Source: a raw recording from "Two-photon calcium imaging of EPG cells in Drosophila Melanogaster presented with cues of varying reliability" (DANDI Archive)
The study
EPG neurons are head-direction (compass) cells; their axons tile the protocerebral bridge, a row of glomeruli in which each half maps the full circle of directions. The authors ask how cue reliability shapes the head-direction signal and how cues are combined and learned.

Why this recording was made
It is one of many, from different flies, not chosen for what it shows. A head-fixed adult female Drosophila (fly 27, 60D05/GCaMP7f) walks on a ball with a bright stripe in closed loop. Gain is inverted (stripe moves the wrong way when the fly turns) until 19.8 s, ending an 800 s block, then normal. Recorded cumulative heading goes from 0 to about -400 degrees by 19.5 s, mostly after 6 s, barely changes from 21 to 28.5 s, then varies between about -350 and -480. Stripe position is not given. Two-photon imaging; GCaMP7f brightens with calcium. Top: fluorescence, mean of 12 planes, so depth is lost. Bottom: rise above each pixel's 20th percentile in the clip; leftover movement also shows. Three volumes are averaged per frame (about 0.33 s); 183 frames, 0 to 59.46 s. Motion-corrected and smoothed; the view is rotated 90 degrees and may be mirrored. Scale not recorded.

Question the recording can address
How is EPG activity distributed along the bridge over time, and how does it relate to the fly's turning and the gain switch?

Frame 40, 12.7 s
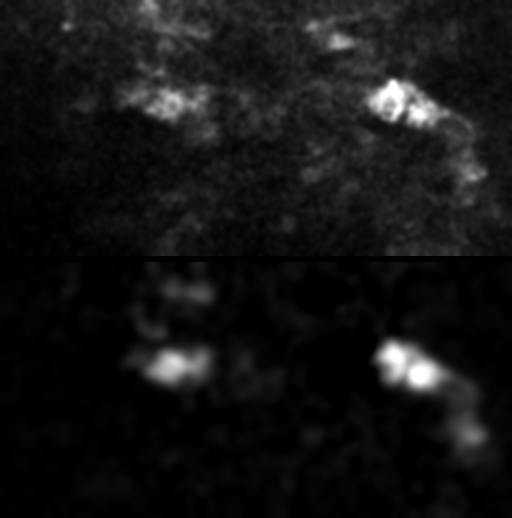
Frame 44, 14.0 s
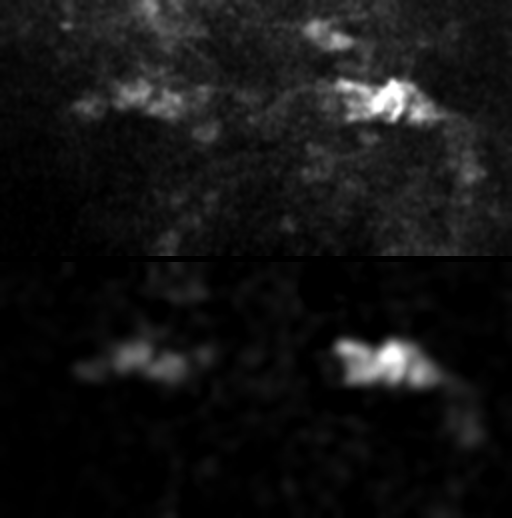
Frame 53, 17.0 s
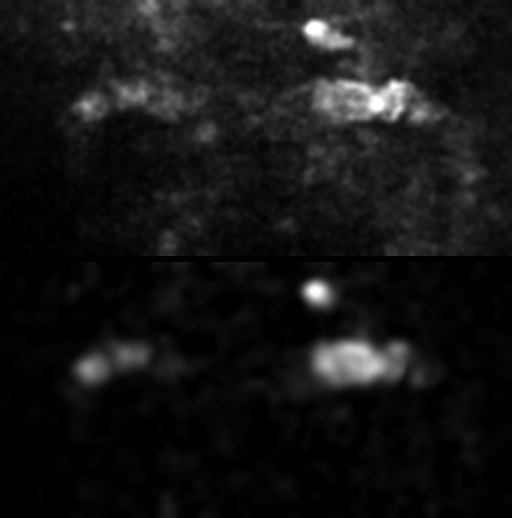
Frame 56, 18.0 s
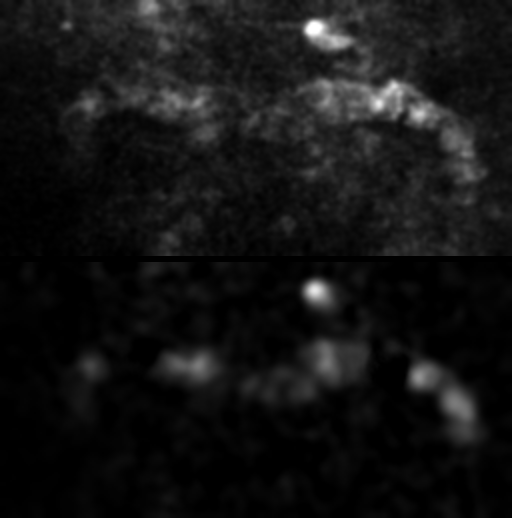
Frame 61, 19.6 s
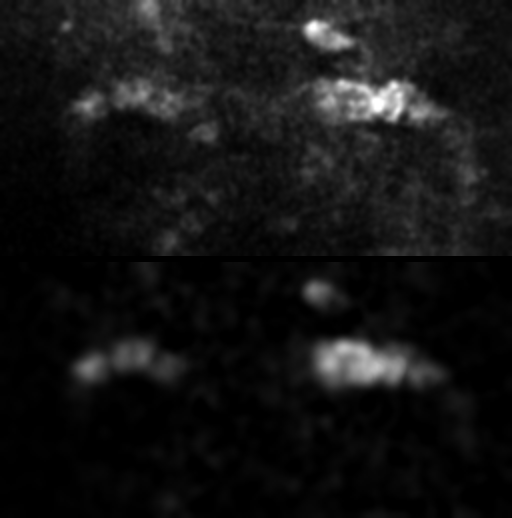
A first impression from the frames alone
The bump dissolves into weak activity at two sites for about a second, then re-forms near its old heading. Frames: from 18.0 to 18.9 s the measured rise is weak and split between the outer arm and the medial glomeruli of the brighter half, with a matching pattern in the other half. By 19.6 s one bump lies close to its 17.3 s position. Turning is modest. The gap between the sites lies over a glomerulus with a high clip baseline, so flattening is safer than true division. Inference: a weakened single-bump state under cue conflict, with memory of the earlier heading held by residual activity or by the visual input. A fast jump away and back, blurred by averaging, is the alternative. The re-formation comes before the gain switch.

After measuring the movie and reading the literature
Fly compass briefly points two ways before recovering
In one fly, for four consecutive frames (about 1.3 seconds), the single patch of activity that marks heading was replaced by weaker activity at two sites roughly 150-200 degrees apart, and then one patch returned near its old place; one quick hop away and back, blurred by averaging and the slow calcium signal, could also have produced this.

What could not be tested comes first: unaveraged volumes, stripe position and full-rate yaw are missing. Each frame averages three volumes and calcium decays slowly, so averaging alone could turn one hopping bump into two apparent bumps. Averaging planes loses depth but is unlikely to mix separate glomeruli along the bridge (inference).

EPG neurons normally carry one bump per half of the bridge. In this fly, near the end of 800 s of inverted gain, the bump followed the stripe from 8.2 to 17.5 s (slope +0.96 against heading). In 4 of 183 frames, 18.0 to 18.9 s, the single bump was lost.

The loss is real. Population-vector strength fell from 0.52 to about 0.10 for three frames and 0.24 for a fourth, one-bump fits fell below R2 0.5, and by 19.6 s a normal bump was back 12 deg from its 17.0 s position. Both halves show it, static tissue did not move in plane, and other normalisations agree.

'Weak' is half right. Peaks fell and raw rise fell by roughly 15-25%, but mean normalised activity hardly changed. The first reader preferred flattening of one bump to division. In 4 of 4 frames a sum of two ordinary bumps, 150-200 deg apart with weights adding to 0.95-1.07, beats one bump and a flat profile.

That does not show two bumps at one instant. After decay correction frame 56 lies mostly at the second site, and one bump leaving at about 17.9 s and returning at about 18.6 s fits at rmse 0.071, or 0.090 with faster decay. This model fits clean movements only loosely, so it leaves the excursion open rather than proving it.

The cause is untested. At 18 s the fly had turned about once round, so the stripe was probably where it was at 0-5 s; the second site is where the bump sat at 3-5 s, but at 1.3 and 2.3 s it sat elsewhere with nearly the same heading. The offset relative to the stripe differed by about 90 deg afterwards. An older association competing with the current one is an inference from one event.

Repeats are few: 4 of 5 other movies have moments without a single bump, but 0 of 5 has a four-frame two-site state, and fly 24 has two-frame cases under both gains. Dependence on inverted gain is not shown.

The nearest paper opened is the source, PMC12321575, which describes unpredictable bump motion early in the inverted block and discards poorly fitted time points. What remains is one measured example of bump jumping or competition, kinds of event I believe are known, with modest interest.

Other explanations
1. Jump away and back, blurred (the reader's stated alternative): about 50%; not excluded.
2. One weakened bump (the reader's preferred view): about 6%. Against: one-bump and flat fits lose in 4 of 4 frames. For: peaks fell, raw rise fell by roughly 15-25%, and the dip between sites is shallow in the right half and mixed with decaying signal.
3. Broad bump from lowered cue drive: about 4%. It predicts one broad peak, not two maxima with a dip; for it, frame 59 is broad.
4. Full fast rotation: about 3%. Sampled heading changed -86 deg from 16.5 to 19.5 s, and the remaining arc rose only to 0.13-0.20; a rotation between 1.5 s samples is not strictly excluded.
5. Movement, display or baseline artefact: about 2%. No in-plane shift, halves agree, survives re-normalisation. A z-shift cannot be fully excluded.

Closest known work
Nearest opened: PMC12321575 (opened in parts; source). Same recordings and inverted gain; less informative cues give wider bumps, and bump motion is unpredictable early in the block. Left as new: one measured example of a four-frame two-site profile with an offset change.
PMC10060160 (passages opened): mouse head-direction network gain (total activity) varies with drift and reset. Differs: mouse, and here total activity is mostly kept while the profile splits.
PMC13450861 (passages opened): model in which bump motion broadens the time-averaged profile while the instantaneous bump stays fairly constant; close to the excursion rival, over 10-100 ms.
PMC11365315 (passages opened): model switching from averaging to winner-take-all at large conflict; cites flies shown two stripes. One stripe here.
PMC5440168 (passages opened): fly; speculates that reduced bump amplitude lets distant E-PG activity move the bump.
PMC9729112 (passages opened): dopamine and visual plasticity; no such event in the passages.
Seelig and Jayaraman 2015, Kim 2017 and Fisher 2019 (bump jumps, competing bumps) are recalled leads, not opened; they may well contain the same kind of event.

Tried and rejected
- Display baseline as cause: rejected; three other normalisations also give low R.
- In-plane motion: rejected. Z-shift: not fully excluded.
- Specific to inverted gain: not supported. Main movie has 2 flattenings before 19.8 s and 0 after, but fly 24 has two-frame two-site states under both gains.
- Two-site detector is not unique to this event: it also flags single frames in the main movie (6 and 24, or 6 and 21 with other blocks), and 7, 1 and 3 frames in flies 24, 16 and 21. Frame 24 is an ordinary jump, so a single flagged frame means little; the run of four is what stands out. Frame 22 did not pass the stricter test.
- One-way jump with decay: worse (0.095) than out-and-back (0.071) at decay 0.5.
- The 51 s control had no large jump, so only the 12 s movement tests the jump model on a visible case, and the fit there is looser (0.11) than in the episode.
- One literature search failed because none were left, so absence from print is not established.

